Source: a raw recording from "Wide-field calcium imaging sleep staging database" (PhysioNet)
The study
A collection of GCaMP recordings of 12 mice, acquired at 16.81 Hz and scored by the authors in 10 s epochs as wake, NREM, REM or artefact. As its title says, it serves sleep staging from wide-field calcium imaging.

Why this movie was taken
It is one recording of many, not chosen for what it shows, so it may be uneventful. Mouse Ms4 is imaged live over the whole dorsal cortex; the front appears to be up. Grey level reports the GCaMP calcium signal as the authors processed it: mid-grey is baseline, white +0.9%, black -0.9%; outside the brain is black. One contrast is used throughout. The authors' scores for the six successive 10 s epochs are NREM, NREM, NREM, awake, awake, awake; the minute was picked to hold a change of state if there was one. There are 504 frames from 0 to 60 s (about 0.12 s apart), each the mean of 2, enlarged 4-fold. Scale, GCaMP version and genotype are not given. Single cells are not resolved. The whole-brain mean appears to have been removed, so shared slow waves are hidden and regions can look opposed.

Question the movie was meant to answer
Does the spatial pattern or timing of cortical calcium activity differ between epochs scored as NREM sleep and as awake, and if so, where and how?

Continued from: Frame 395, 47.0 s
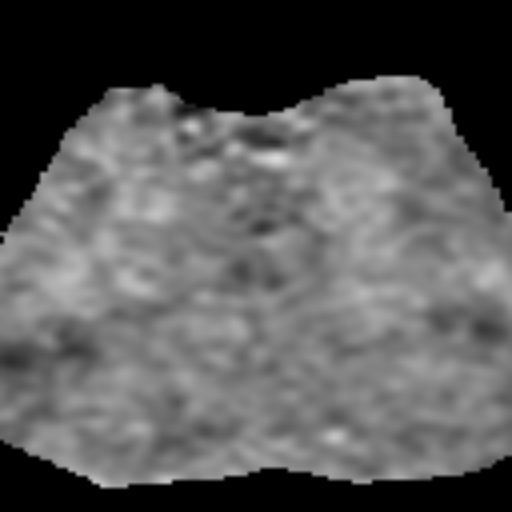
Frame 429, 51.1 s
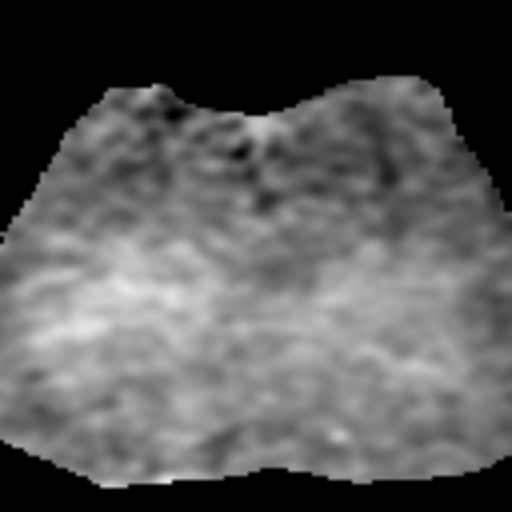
Relative activity passes from frontolateral cortex to a broad somatosensory-parietal band, and crossing into the third awake epoch does not stop these swings. After 47.0 s frontolateral and lateral cortex stay modestly raised until about 49 s, with somatosensory cortex highest along the lateral margin of one hemisphere near 48.8 s. Visual cortex of the opposite hemisphere gives a short unilateral rise at 47.8 s, is low posterolaterally by 48.1 to 49.0 s, and rises again at 49.6 to 49.8 s beside a compact somatosensory dip. These local, one-sided visual events interrupt the apparent backward shift of the earlier dip, so they do not extend a travelling wave. They may be local up states or waking visual activity.

Frontolateral cortex falls on both sides at 49.2 to 49.8 s. Contrast flattens at 50.3 s, then a broad somatosensory-parietal band rises bilaterally by 51.1 s, more strongly in one hemisphere, as frontal cortex, probably motor, falls again. Repeated frontal down states could explain this pattern, as at 4.5 s, but sensory activation during waking would give the same relative map.

The frontal midline patch changes shape throughout, so vessel or tissue motion remains likely.

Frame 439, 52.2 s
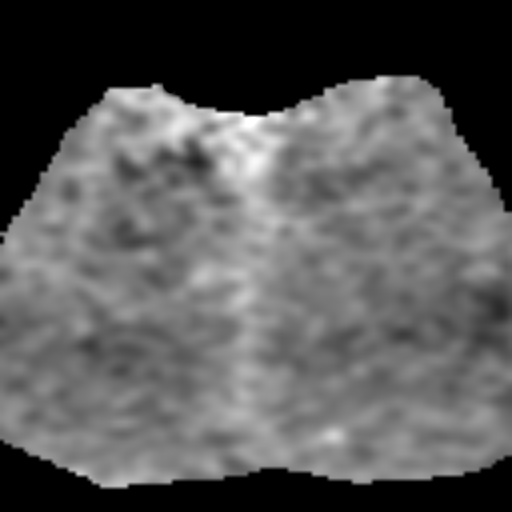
Somatosensory and parietal cortex lose their shared advantage in both hemispheres, while frontolateral, probably motor, cortex recovers, still in an epoch scored awake. The band holds until about 51.4 s, as the frontolateral dip deepens along the lateral margin of one hemisphere. It then fades gradually, and by 52.2 s parietal cortex is slightly below the brain-wide mean on both sides.

As the band weakens, the midline strip builds from the front at 51.7 s, with a separate posterior patch by 51.9 s, and runs almost the full length by 52.2 s. This repeats the NREM order at 0.6 to 1.7 s. An up state ending in a cortex-wide down state would explain it: the regional contrast flattens, and the neuron-poor sinus looks bright once the mean is removed. Medial neurons activating late, or a blood-volume change with arousal, could give the same strip.

The posterior midline edge flashes bright at 51.3 s and is dark by 51.7 s, too abruptly confined to the margin to be convincing neuronal activity; slight movement is likelier.

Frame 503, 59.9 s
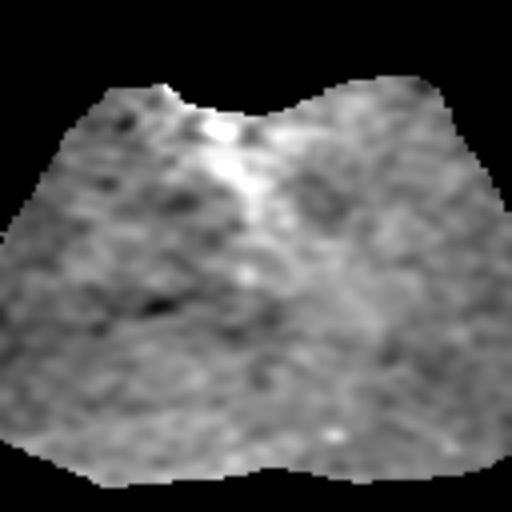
The cortex settles into a steadier map for the rest of this awake epoch: medial cortex relatively active, lateral cortex relatively inactive. A raised zone runs from the frontal midline obliquely into sensorimotor and parietal cortex of one hemisphere from about 52.8 s, peaks there at 56.3 to 57.9 s, then weakens. Lateral to posterolateral cortex is low on both sides, deepest opposite at 54 to 56 s. Frontolateral cortex rises briefly at 54 s, mainly on one side, and dips on both by 57.4 s.

Fast fluctuations shrink as well. Between 1 and 4 Hz, visual and somatosensory signals fall to about half their recent size in the last five seconds, and paired visual rises are nearly absent. Loss of slow waves in settled waking would fit both changes, although earlier stretches of NREM also had weak visual rises.

The frontal midline stays well above the mean throughout, while the posterior strip has largely gone. A single down state would not last seven seconds, so it cannot explain this persistence; slow blood-volume change, tissue displacement or sustained medial activity could. The fixed parietal sliver is probably a vessel. By 59.9 s posterior cortex is slightly raised. No clean switch marked 30 s; steadiness here is a tentative waking difference.

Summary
Cortical populations raise GCaMP fluorescence when firing brings calcium into their cells. In NREM, other work shows them alternating together between up and down states, coordinated by callosal and thalamic connections; arousal normally breaks this up. Here only differences between regions survive mean removal. Under NREM scores, visual cortex rose in paired pulses about half a second apart (2.1 and 2.6 s), and somatosensory cortex dipped on both sides (6.4 to 6.7 s). From about 10 s frontal cortex was usually more active than posterior cortex. Twice, raised activity swept forward from visual into parietal cortex (23.4 to 24.3 s and 26.6 to 27.9 s). Posterior dips continued across 30 s. Under awake scores, frontolateral cortex burst at 30.8 and 45.8 to 46.2 s, visual pulses returned at 33.6 to 35.4 s, tissue probably moved at 38.8 to 39.1 s, and a somatosensory trough moved backward from 44.4 s. From 52.8 s the map steadied. Up and down states remain inferences.

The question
Partly, and weakly. Nothing switches cleanly at 30 s: half-second posterior dips continue at 29.8, 30.3 and 30.8 s. Fast (1 to 4 Hz) fluctuation of visual cortex is large in the first and third NREM epochs and still large in the first awake epoch, then declines, to its lowest in the last five seconds. Two other recordings of this mouse also show it large in NREM, and one of them just after, but the second NREM epoch here was already weak. Two frontolateral bursts, the largest in the minute, both fall in awake epochs; motor cortex is most active in waking in other mice (PMC9653484), yet another recording of this mouse has frontal events as large during NREM. A steady frontal advantage does not separate the states, since it spans 10 to 23 s of NREM and is absent at the end. The final steadiness may be a waking sign. One transition in one mouse, without EEG, EMG or the removed mean, cannot tell persisting sleep from waking activity or exclude a difference in the shared slow waves.

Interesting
First, fast fluctuation outside the frontal midline is concentrated in visual cortex of both hemispheres and is larger in one. Local slow waves could produce it, as could visual activity or uneven optics. Confidence is high for the location, low for a link to sleep; two other mice did not show the same focus. EEG over visual cortex in many transitions would test it.

Second, activity sweeps forward before the transition (23.4 to 27.9 s) but from front to back under awake scores (44.4 to 47.2 s). Slow waves on different routes could do this, as could motor activity recruiting sensory cortex. Confidence is moderate for the order and low for the cause, as margin movement accompanies the forward sweeps and the late trough is unequal between hemispheres. EEG, EMG and whisker video would separate these.

Third, the posterior midline strip tends to brighten when somatosensory and parietal cortex dip, and the frontal strip to darken when frontal cortex rises. A neuron-poor sinus could expose hidden cortex-wide swings, but some midline flashes reverse within 0.12 s, too fast for GCaMP, so motion also contributes. Restoring the mean and imaging a haemodynamic reference channel would test it.

